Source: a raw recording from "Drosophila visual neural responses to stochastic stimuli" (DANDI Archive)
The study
The authors alter ion channel expression in single cell types of the Drosophila motion-detection circuit and ask how the timing of the inputs to the direction-selective T4 and T5 cells relates to their speed tuning. T4 receives excitation from Mi1 and Tm3 and inhibition from Mi4 and CT1.

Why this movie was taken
It is one of many recordings collected to measure visual responses of individual cell types in control and manipulated flies; it was not chosen for what it shows and may be uneventful. A living female fly with RNAi against the glutamate-gated chloride channel GluCl in Mi1 is imaged by two-photon microscopy (930 nm) in the optic lobe. Mi1 neurons carry GCaMP6f (grey, brighter when calcium rises). There is one fluorescence panel. The session used visual stimuli, but what was shown during this clip, and when, is not stored; horizontal stripes or uniform flicker are probably stray stimulus light. The clip covers 0 to 59.69 s in 195 frames, each averaging 4 raw frames (about 0.31 s), so faster changes are blurred. Times assume 13 Hz; the series header says 3 Hz, taken to be an error. Stored frames appear already motion-corrected, which can leave black margins and jumps. Contrast is fixed, bleaching is uncorrected, orientation may be rotated or mirrored, and scale is unrecorded.

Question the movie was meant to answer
How does calcium in Mi1 neurons vary over time during a visual-stimulus session when GluCl is targeted in these cells?

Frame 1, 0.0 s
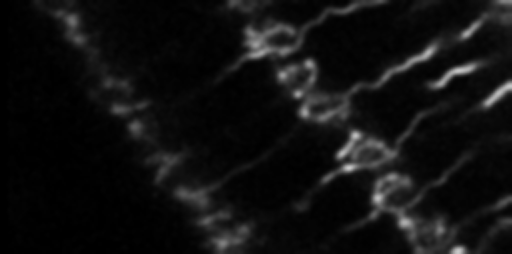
Mi1 neurons carry brightness-increase (ON) signals through the fly medulla, with about one cell per visual column. From other work, photoreceptors drive L1, which hyperpolarises to light and so releases less glutamate. Because glutamate inhibits Mi1 through GluCl, its withdrawal helps Mi1 depolarise and calcium enter. Mi1 then releases acetylcholine onto T4 dendrites in layer M10, one of the timed inputs from which T4 computes motion direction. Here RNAi targets GluCl in Mi1, so the recording probes whether losing that input changes the calcium response. The effect may be small: in published work, losing GluClα throughout the fly abolished Mi1's ON responses, but RNAi in Mi1 alone left its flash responses not significantly different from controls, so other inhibitory routes probably contribute [PMC6845231].

The Mi1 arbors form a repeating row, one loop-shaped tuft per column, with varicosities along the loops where synapses are probably concentrated. Neurites run from this row in both directions, some reaching a fainter, beaded second layer. The main row is probably M5, lying between M1 and the M9/10 terminals, though orientation is unrecorded. Broken neurites are leaving the optical plane.

GCaMP6f lights the arbors and neurites at differing levels, but one frame cannot separate calcium from indicator amount or focal depth. I take this as the starting reference, with no response yet identifiable.

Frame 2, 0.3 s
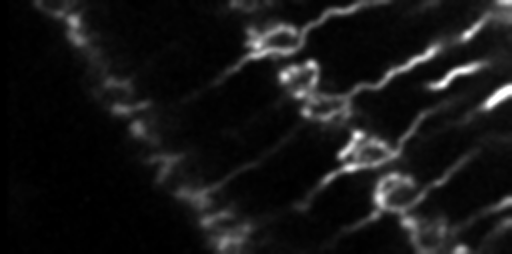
Mi1 calcium may have begun to rise broadly, but this first step does not establish a response. The neurites on the far side of the loop row from the faint beaded layer gain between half and double their brightness within 0.3 s, a speed GCaMP6f could follow if a shared input depolarised several columns. Most tufts gain roughly a third to a half, although two change little. However, the same interval changes which parts of the cells are in view: dim stretches of neurite appear beside bright ones, one loop becomes a cleaner open ring, and the upper edge of another tuft fades. Arbors do not remodel this fast, so the brain probably moved slightly in depth, bringing some neurites nearer to focus.

The beaded layer, probably M9/10, brightens too, by about half at its upper end and only about a tenth to a quarter at its lower end. If calcium did rise, it may therefore have reached terminals as well as arbors. These are the first moments of the recording, so the start of laser scanning could itself have lit the eye or disturbed the brain; that is a guess. Brightening that persists or recurs with the anatomy held steady would favour calcium.

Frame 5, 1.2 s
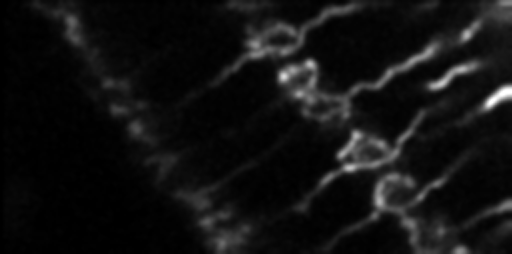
Mi1 calcium probably fell in several columns after the high point at 0.3 s, but not all at once. The second tuft of the row, its far-side neurite and the tuft just below it lose about a fifth to a quarter by 0.6 s. The uppermost tuft loses only a tenth by then, and the C-shaped tuft holds until it drops near 0.9 s. By 1.2 s the uppermost, triangular and C-shaped tufts are all down by about a quarter to a third, while the second tuft has begun to recover. These drops are within reach of GCaMP6f's decay. The 0.6 s dip alone would be weak evidence, because the arbors also blur as though the brain shifted in depth. By 1.2 s, however, the triangular tuft and the short neurite beside it have nearly regained their 0.3 s outlines while remaining dimmer, which supports a calcium fall and makes part of the earlier rise more likely to have been calcium.

Focus still contributes, since the triangular cell's far-side neurite keeps its brightness while its tuft dims. The beaded layer loses about a third, so terminals fall along with arbors. A light decrease could make L1 release more glutamate and lower Mi1 calcium through any remaining GluCl, but early bleaching is also possible, and without stimulus timing neither the trigger nor an effect of the knockdown can be identified.

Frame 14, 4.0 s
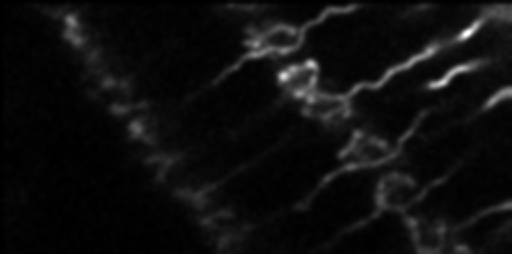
Mi1 neurons lose much of their initial signal, and then neighbouring columns diverge, which a single shared light input would not easily explain. The triangular tuft, the C-shaped tuft and their neurites dim gradually from 1.2 s, each to about half by 4.0 s, and the small tuft between the second and triangular cells also fades. A thick neurite on their far side stays bright until 3.1 s, then falls by more than half by 4.0 s. Meanwhile the uppermost tuft loses about two fifths by 2.8 s and recovers between 3.4 and 3.7 s. The second tuft dips later, at 3.4 s, and recovers at 4.0 s.

The beaded layer, probably M9/10, follows a similar split: it fades until about 3.1 s, then recovers at its upper and middle parts by 4.0 s while its lower end stays dim. This is the best hint so far that terminal calcium tracks that of the arbors. The widespread early decline could be the end of a response to the start of scanning or stimulation, with some initial bleaching, but recovery in only some cells needs a local cause. Since outlines stay largely stable, calcium is likely, though a slight tilt in focus could contribute. Mi1 receptive fields are known to be small, so local contrast differences could produce this pattern; the stimulus remains unknown.

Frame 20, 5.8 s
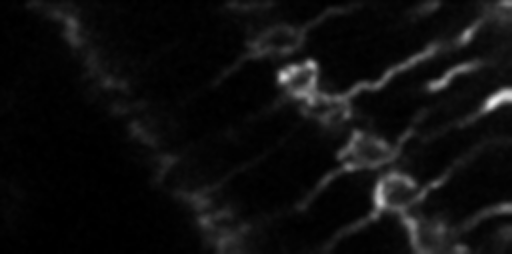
Mi1 calcium now shifts from one column to another, strengthening the case for independent, column-by-column signalling. The C-shaped tuft, among the dimmest at 4.0 s, climbs steadily from about 4.6 s and is brightest at 5.8 s, with its neurites on both sides brightening alongside it. The thick neurite beyond it is already brighter by 4.6 s and stays high. Meanwhile the uppermost tuft fades throughout, and the tuft below it brightens first, then dims late together with its far-side neurite. The triangular tuft, lying between the rising and falling columns, recovers only slightly, so no orderly wave crosses the row.

The probable M9/10 terminals fade in the upper and middle parts while the lower end holds or brightens slightly, loosely matching the arbors. Softer detail at 5.8 s suggests another depth shift, but the C-shaped rise began earlier with a steady outline, favouring calcium. Local light changes probably drive this, though the stimulus and any knockdown effect remain unresolved.

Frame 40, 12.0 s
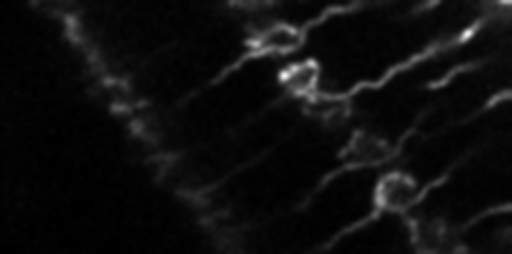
Mi1 calcium again rises and falls column by column, and the repeat of an earlier pattern strengthens the case for real, local activity. The C-shaped tuft eases, rebounds briefly near 7.4 s when the uppermost and triangular tufts also brighten, reaches a low at 8.0 to 8.3 s, climbs to a strong peak at 9.8 s and falls by half by 12.0 s. Neurites on both sides of it follow, as expected if depolarisation spreads through one cell. That outline stays steady, and each main phase lasts one to two seconds, slower than GCaMP6f itself, so the input probably changes slowly. The thick neurite beyond it also peaks at 9.8 s but is still dim at 8.9 s, when the tuft is already rising, which a simple focus tilt explains poorly.

The uppermost tuft and both its neurites brighten sharply between 11.1 and 12.0 s as the C-shaped cell declines. The middle beads where its neurite enters the probable M9/10 layer nearly double with it, so they are probably its terminal. At 8.0 s a neighbouring bead group brightened instead, together with the second tuft, so different columns appear to have their own terminals in view. Mi1 clearly remains modulated despite the RNAi; whether its responses are altered needs controls and stimulus timing.

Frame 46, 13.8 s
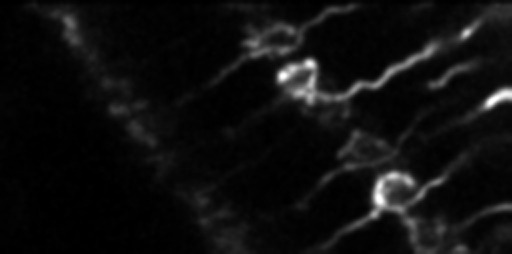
Mi1 activity moves between columns again: calcium rises in the C-shaped cell and in the second tuft of the row while the uppermost cell declines. The C-shaped tuft brightens within about 0.6 s, together with its neurites, then largely holds to 13.8 s after a dip at 12.9 s. That rise is faster than its earlier ramps, so its input can change quickly. The second tuft also rises by 12.6 s, and its far-side neurite is clearly brighter by 13.2 s. The triangular tuft between them stays weak, consistent with separate local inputs.

Tissue blur at 12.6 to 12.9 s implies a depth shift, but the gains outlast the return of sharp detail, favouring calcium. The thick neurite beyond is less reliable: it dips at 13.5 s and rebounds by 13.8 s while the C-shaped tuft barely changes, so it probably belongs to another cell or moves through focus.

The middle beads at the end of the uppermost cell's neurite fade by nearly half along with its tuft, which again fits their being its M9/10 terminal. No bead group rises with the C-shaped cell, because its neurite leaves the field before reaching the beaded layer.

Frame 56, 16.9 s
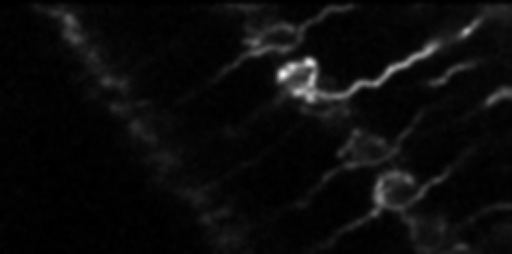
Mi1 calcium drains from the C-shaped cell while the second and uppermost cells of the row briefly recover, so activity again diverges between columns. The C-shaped tuft and its neurites lose about a fifth at once after 13.8 s, hold until about 15.4 s, then fall to less than half of the starting level by 16.9 s with the outline preserved. This stepped decline suggests that depolarising input is withdrawn in stages, as GCaMP6f's own decay would be faster and smoother. The second tuft dips until about 15.4 s, rises with its far-side neurite by 15.7 to 16.0 s, then eases back as the neurite stays bright. Its recovery during the C-shaped cell's fall argues against bleaching or a general loss of focus.

The thick neurite holds until 14.8 s and then falls sharply by 15.4 s, much like its drop near 3.5 s. This different time course supports its belonging to another cell, with a faster loss of input. The triangular tuft stays weak.

The uppermost tuft dips at 15.4 s, peaks at 16.0 s and fades by 16.9 s, and the middle beads at the end of its neurite follow the same course. Beads elsewhere in the probable M9/10 layer brighten at 16.0 s too, so a small focus change on that side may add to the rise.

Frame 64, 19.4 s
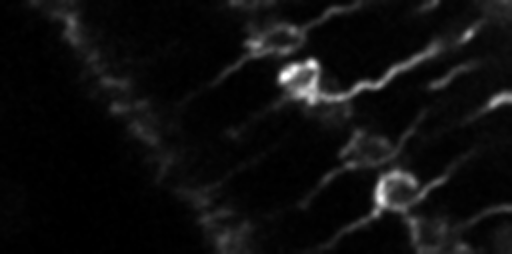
Mi1 calcium rises again in the C-shaped cell, this time while the second cell of the row stays active, so neighbouring columns need not alternate. The C-shaped tuft starts to brighten by 17.2 s, climbs steeply by 17.8 s with its neurites, then holds near that level to 19.4 s. A quick rise followed by a plateau suggests that depolarising input arrives fast and is sustained.

The adjoining ring-shaped cell, the lowest in view, more than doubles at the same step and then eases, and the thick neurite jumps from dim to bright and partly declines by 19.1 s. A light change covering neighbouring columns could drive all three. Tissue softens at 17.8 s and the uppermost cell dims at that moment, so a depth tilt probably adds to the step, but the C-shaped cell's gain outlasts the return of sharp detail, favouring calcium there. The different decays still fit separate cells.

The uppermost tuft recovers later, at 19.1 to 19.4 s, and the middle beads at the end of its neurite strengthen slightly with it. The triangular tuft stays weak. The second cell's far-side neurite is dimmer than at 17.5 s although its tuft brightens; a small focus tilt probably explains this better than calcium falling in only one part of the cell.

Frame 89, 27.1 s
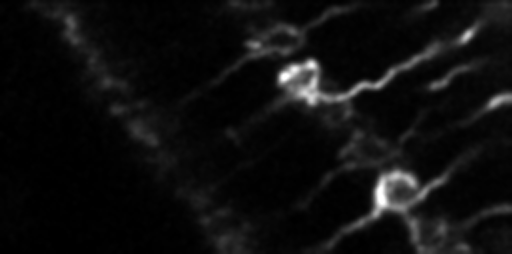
The C-shaped Mi1 cell moves to a higher calcium level and stays there for several seconds, its longest elevation so far. The tuft is little changed at 20.6 s, begins to rise by 20.9 s, is clearly brighter with both its neurites by 21.8 s, dips at 22.8 s and then holds to 27.1 s, about two fifths above its 20.6 s level. GCaMP6f decays much faster than this, so calcium entry is probably being sustained or repeatedly renewed. In other work, a light step gives Mi1 a calcium transient that settles within about 2 s to a plateau [PMC6845231], so steady light or changing local input could both contribute. The same study found no significant change in Mi1 flash responses after GluClα RNAi in Mi1, so a slowed response from the knockdown is possible but not the simplest reading.

The thick neurite brightens first, by 20.6 s, then swings several times and is lower from 22.8 s while the C-shaped cell recovers, again suggesting a different cell. The uppermost tuft peaks near 23.4 s, together with the middle beads at the end of its neurite. The second tuft stays bright throughout, while the triangular tuft and its far-side neurite fade. These opposing changes argue against bleaching alone, although blur from about 23.7 s implies a depth shift that probably adds to the triangular cell's dimming.

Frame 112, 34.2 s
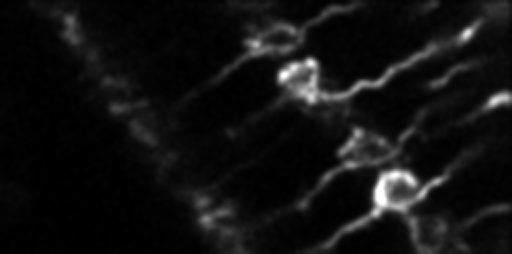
The triangular Mi1 cell, weak for most of the recording, now shows a clear rise in calcium. Its tuft stays dim through 33.5 s, then more than doubles by 34.2 s along with the neurites on both sides. The outline was already recognisable and the adjacent C-shaped tuft hardly changes, so depolarisation of this one cell, probably by a local light change, fits better than a focus shift.

A beaded cluster in the lower part of the probable M9/10 layer brightens at the same time, and the cell's neurite can be faintly followed toward it. This is the best evidence yet that calcium rises in arbor and output terminal together, which would let Mi1 release acetylcholine onto T4, although continuity is not fully resolved.

The C-shaped cell steps up by about a fifth near 29.5 s and stays there, extending its elevation to about 12 s. The adjoining lowest cell brightens with that step, its tuft nearly doubling and then falling back within about a second, and the thick neurite rises too. Neighbouring columns can therefore share an input, although the uppermost tuft dims at that moment and a depth tilt may contribute. The uppermost tuft is brighter again by 32.9 s. Without matched stimulus timing, the prolonged activity cannot be attributed to GluCl knockdown.

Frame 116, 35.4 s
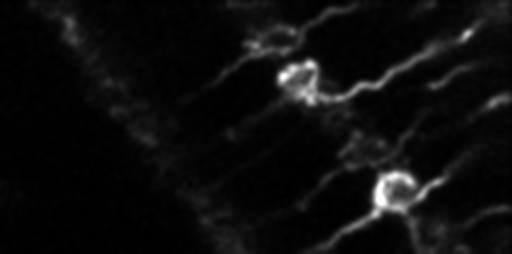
The triangular Mi1 cell is losing the calcium it had just gained, so its response was a transient of about two seconds rather than the start of a long elevation. Its tuft and the neurites on both sides dim step by step from 34.2 s and are weak by 35.4 s, with the outline still recognisable. The C-shaped and second cells stay bright with sharp edges, so bleaching or a general focus loss fits poorly. The depolarising input probably fell away over about a second, letting pumps and buffers clear the calcium.

The lower beaded cluster fades over the same period, already weaker by 34.5 s. Rising and falling with this tuft strengthens its assignment as the cell's M9/10 terminal, although the rest of that layer also dims somewhat, so a small local depth change may contribute.

The thick neurite holds through 35.1 s, then drops abruptly, again on its own timing. Brief and sustained activity thus coexist in Mi1 cells of the same genotype, so knockdown alone need not explain the C-shaped cell's long elevation.

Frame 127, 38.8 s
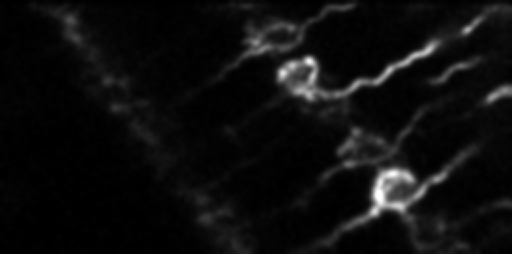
Mi1 activity mostly holds its pattern: the C-shaped cell keeps its high calcium, extending its elevation to about 17 s, while the triangular cell stays weak after its transient, recovering only slightly by 38.8 s. Two neighbouring columns holding such different levels again points to local, sustained or renewed drive, though a difference in indicator amount could add to the contrast.

The clearest change is probably not calcium. By 38.8 s the far-side neurites of several cells sharpen and can be followed farther, and the second cell's neurite brightens strongly while its tuft dims slightly. Depolarisation of that cell should raise both, so a depth tilt bringing this side into focus fits better.

The thick neurite recovers by 36.0 s, dims as the tissue blurs at 36.6 s and is bright again at 36.9 s. This weakens my reading of its abrupt drop at 35.4 s as independent signalling; movement through focus may explain part of it. The probable M9/10 terminals show no lasting rise.

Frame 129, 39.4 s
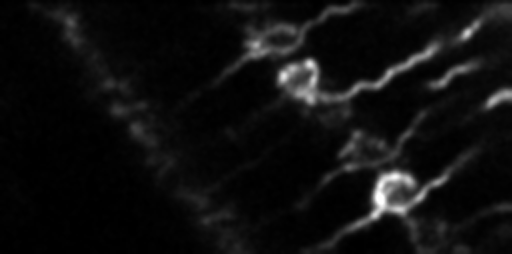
Mi1 calcium shows no convincing new response over these 0.6 s. The C-shaped cell stays high, and the triangular tuft stays weak, so neighbouring columns keep their separate activity levels.

The outer stretches of the second and C-shaped cells' far-side neurites fade slightly, while the triangular cell's far-side neurite brightens by about a third close to a tuft that does not change. Calcium rising in a whole cell should raise both, so this fits neurites moving through focus, and it supports reading the second neurite's gain at 38.8 s as focus.

The uppermost tuft, its neurite toward the probable M9/10 layer and the middle beads at the end of that neurite all become somewhat brighter together. Because arbor, neurite and probable terminal change in step, a small calcium rise in that cell is as likely as focus.

A short, isolated neurite beyond the row brightens by 39.1 s and holds. It could belong to another Mi1 cell gaining calcium, but with no tuft visible to confirm this, movement into focus is equally possible.

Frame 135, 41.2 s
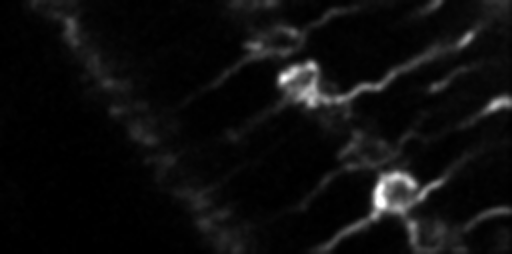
Mi1 cells mostly hold their calcium pattern, and the largest changes here probably come from a new depth shift. The C-shaped cell stays high, extending its elevation to about 19 s, and the triangular cell stays weak. Until 40.6 s the outlines are steady while the uppermost tuft, the isolated neurite and the thick neurite dim, which may be a small calcium decline.

Between 40.9 and 41.2 s different stretches of neurite come into view within about half a second. The far-side neurites of the second and C-shaped cells lose a third or more of their brightness while their tufts hold, and the second cell's neurite toward the probable M9/10 layer clears. Calcium would not redraw the arbors this way. The lowest cell's arbor beside the C-shaped tuft and its far-side neurite both strengthen at this time, so that cell may also be gaining calcium.

The thick neurite brightens too, and now shows a thin extension running toward the triangular cell's far-side neurite. It could be a branch of that cell, but when the triangular cell responded at 34.2 s its outer neurite doubled while the extension did not brighten clearly. The two neurites more probably cross or pass close by.

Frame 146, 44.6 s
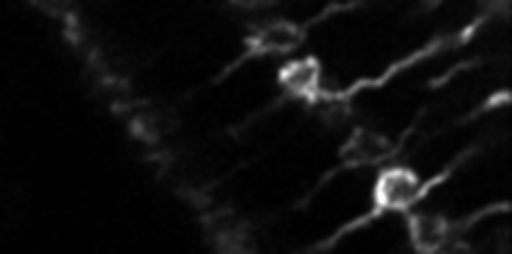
The lowest visible Mi1 cell, next to the C-shaped one, gives the main change of this interval. Its tuft and far-side neurite brighten together over about two seconds, resolve into a clear ring and peak near 43.1 s at more than double their brightness at 40.3 s, then ease by 44.6 s while staying raised. The recent depth shift helped to reveal the ring, but tuft and neurite kept climbing together after that shift while neighbouring tufts stayed level, so a slow depolarisation of this cell probably contributes most.

The C-shaped cell keeps its high calcium, extending its elevation to about 23 s, while the triangular cell beside it stays weak. Sustained or repeatedly renewed local drive remains plausible, though this long without a clear fall, high indicator content or favourable focus may also contribute to its brightness.

The triangular cell's far-side neurite becomes clearer by 42.5 s and can be followed past its apparent junction with the thick neurite's extension, on a steeper course, which fits a crossing. The thick neurite fluctuates and is dimmer again at 44.6 s without a matching fall in the C-shaped tuft. A middle patch of the probable M9/10 layer is brighter at 44.6 s, but it fluctuated earlier and matches no clear tuft response.

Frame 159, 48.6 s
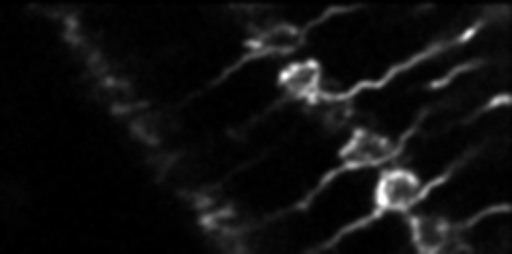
The triangular Mi1 cell responds again, in two steps, each reaching arbor and output terminal together. After a low at 45.8 s its tuft nearly doubles for about one frame at 46.2 s, with both neurites and the lower beaded cluster, then settles slightly above its starting level. Between 48.0 and 48.6 s it brightens abruptly again and further, with both neurites. Its outline holds and neighbouring tufts hardly change at either step, so local depolarisation fits better than a focus shift, although the thick and isolated neurites also brighten at 46.2 s and a small movement may add to that first step.

The lower beaded cluster doubles in both steps, and the cell's neurite can now be followed almost to it. With the 34.2 s event, this makes the cluster very probably this cell's M9/10 terminal. Tuft and beads gain more than the far-side neurite at 48.6 s, perhaps because calcium channels concentrate at synaptic varicosities. The responses also show that the cell's long quiet periods reflect weak drive rather than an inability to respond despite the RNAi.

The C-shaped cell stays high, for about 27 s now, and the lowest cell fluctuates at a raised level. The isolated neurite peaks near 47.7 s, possibly another Mi1 cell responding earlier.

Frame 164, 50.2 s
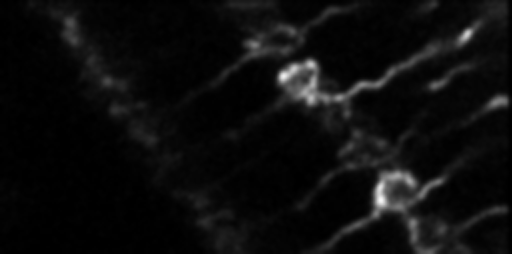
The triangular Mi1 cell's response at 48.6 s ends as a transient of under two seconds, much like the one at 34.2 s. Its tuft loses only a little brightness through 49.2 s, drops clearly by 49.5 s and is dim by 50.2 s, with its neurites on both sides falling alongside it. This pattern suggests that the depolarising input lasted briefly and then withdrew, leaving pumps and buffers to clear calcium. Part of the final slope is probably GCaMP6f's own decay. Such changes are probably graded, since Mi1 is thought to signal mainly without spikes.

The lower beaded cluster also stays fairly bright until 49.2 s and has mostly faded by 49.5 s. Arbor and probable M9/10 terminal have risen and fallen together repeatedly, so the cell's acetylcholine output onto T4 was probably equally brief.

The C-shaped cell now begins to leave its long elevation. Its tuft and its neurite toward the terminal layer both lose about a quarter between 48.6 and 50.2 s, and the adjoining lowest cell dims by about a third. The second tuft hardly changes and outlines persist, so focus or bleaching alone cannot explain these falls, and input to the neighbouring columns has probably weakened as well.

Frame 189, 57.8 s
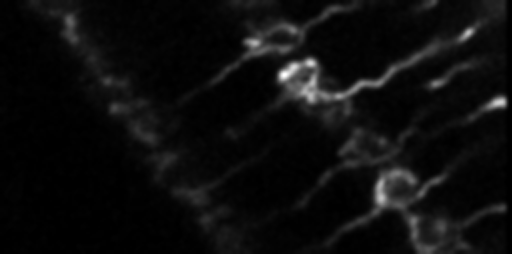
The lowest visible Mi1 cell, whose ring-shaped tuft adjoins the C-shaped one, gives another strong calcium response. Its tuft is dim near 52.9 s, brightens by 53.8 s, peaks with its far-side neurite near 55.1 to 55.4 s and fades by 57.8 s. The tuft reaches a level like that of its earlier peaks, while the neurite is brighter than before. Tuft and neurite changing together over seconds favour a slow depolarisation of this one cell, though a small depth shift may contribute. The uppermost cell brightens from 52.9 to 55.7 s, and the middle beads at the end of its neurite rise with it at first, while the triangular cell stays weak, so drive remains local.

The C-shaped cell goes on losing calcium after its drop near 50 s. Its tuft holds until about 53.8 s, then falls to roughly half of its 48.6 s level by 57.8 s, and its neurites dim with it, consistent with waning input. The second cell stays bright, which argues against bleaching as the main cause.

A thin neurite can again be followed into the probable M9/10 layer, just above the triangular cell's terminal. It leads back to the faint tuft between the second and triangular cells, which was bright at 0.0 s, so those beads are probably that cell's terminal.

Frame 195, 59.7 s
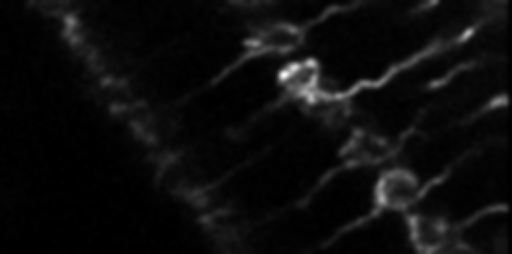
The C-shaped Mi1 cell goes on losing calcium, continuing the decline from its long elevation. Its tuft brightens briefly at 58.2 s, then dims gradually to 59.7 s with its outline intact, to less than half of its 48.6 s level, and its far-side neurite weakens too. Such a slow fall suggests waning depolarising input rather than abrupt withdrawal, though the second cell also dims slightly at the end, so bleaching or focus may add a little. The triangular cell stays weak, and the probable M9/10 terminals show no lasting response.

The thick neurite dims by 58.8 s, partly recovers by 59.4 s and dims again. When it is brighter, its thin extension can be followed almost to a bend in the triangular cell's far-side neurite. The triangular cell does not change in step with it, and the extension did not brighten clearly when that cell responded at 34.2 and 48.6 s, so a crossing remains likelier than a branch.

Over the minute, Mi1 calcium varied column by column, with both brief and prolonged elevations despite GluCl RNAi. Whether knockdown changed their size or timing cannot be judged without controls and stimulus timing.

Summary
Mi1 neurons carry light-increase signals through medulla columns to T4. From other work, light reduces glutamate release from L1, relieving GluCl inhibition so that Mi1 depolarises; here RNAi targets that channel. Mi1 arbors sit in a row, probably M5, with terminals in a fainter beaded layer, probably M9/10.

Most cells started bright and faded over the first few seconds, perhaps after the start of scanning or stimulation, with some bleaching. Calcium then varied largely column by column, alongside small depth shifts. The C-shaped cell fluctuated early, peaking at 9.8 s, rose near 21 s, stepped higher at 29.5 s, and fell from about 49 s to less than half by 59.7 s. The triangular cell was mostly weak but gave brief transients at 34.2, 46.2 and 48.6 s in tuft, neurites and terminal. The second cell stayed bright from about 16 s. The lowest cell rose several times, near 29.8, 43, 47 and 55 s, at 29.8 s together with the C-shaped cell. Inputs were therefore mainly local but sometimes shared. Graded depolarisation is likely, but voltage was not measured.

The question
The movie answers this partly. Calcium in Mi1 cells with GluCl RNAi varies over time, differs between neighbours and includes brief and prolonged elevations. The clearest evidence is the triangular cell's rises at 34.2 and 48.6 s and falls by 35.4 and 50.2 s, against the slow course of the C-shaped cell. Absolute brightness also reflects indicator amount, depth and bleaching. The knockdown's effect cannot be read from this movie. In a control clip, tufts also fluctuated, over about a second, and in a second knockdown clip neighbouring tufts rose and fell mostly together; stimuli are unknown in all three. Published Mi1-specific GluClα RNAi did not significantly change flash responses [PMC6845231]. Averaging over 0.31 s also hides response timing relevant to T4.

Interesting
First, the C-shaped cell stayed elevated for about 28 s, whereas its neighbour's responses lasted under two. Prolonged local input seems likelier than slowed recovery after GluCl loss, since both cells carry the same RNAi. The elevation is fairly certain; its cause is not. Presenting identical local flashes to control and knockdown cells, with a second fluorophore to correct for depth, would test this.

Second, single columns can be traced from arbor to output. The triangular cell's tuft and lower beads rose together three times, and the uppermost tuft and the middle beads at the end of its neurite also fluctuated together throughout. Activity probably reaches terminals with little delay at this resolution. I am fairly confident. Faster single-cell imaging, plus an acetylcholine sensor on T4, could confirm the link and release.

Third, a tuft between the second and triangular cells was bright at 0.0 s and lost about half its brightness within three seconds, together with a thin neurite and the beads it reaches. Their later small fluctuations matched closely, so they are probably one cell. Calcium loss, early bleaching or a depth shift could explain the dimming; I am unsure which. Volumetric imaging would separate them.

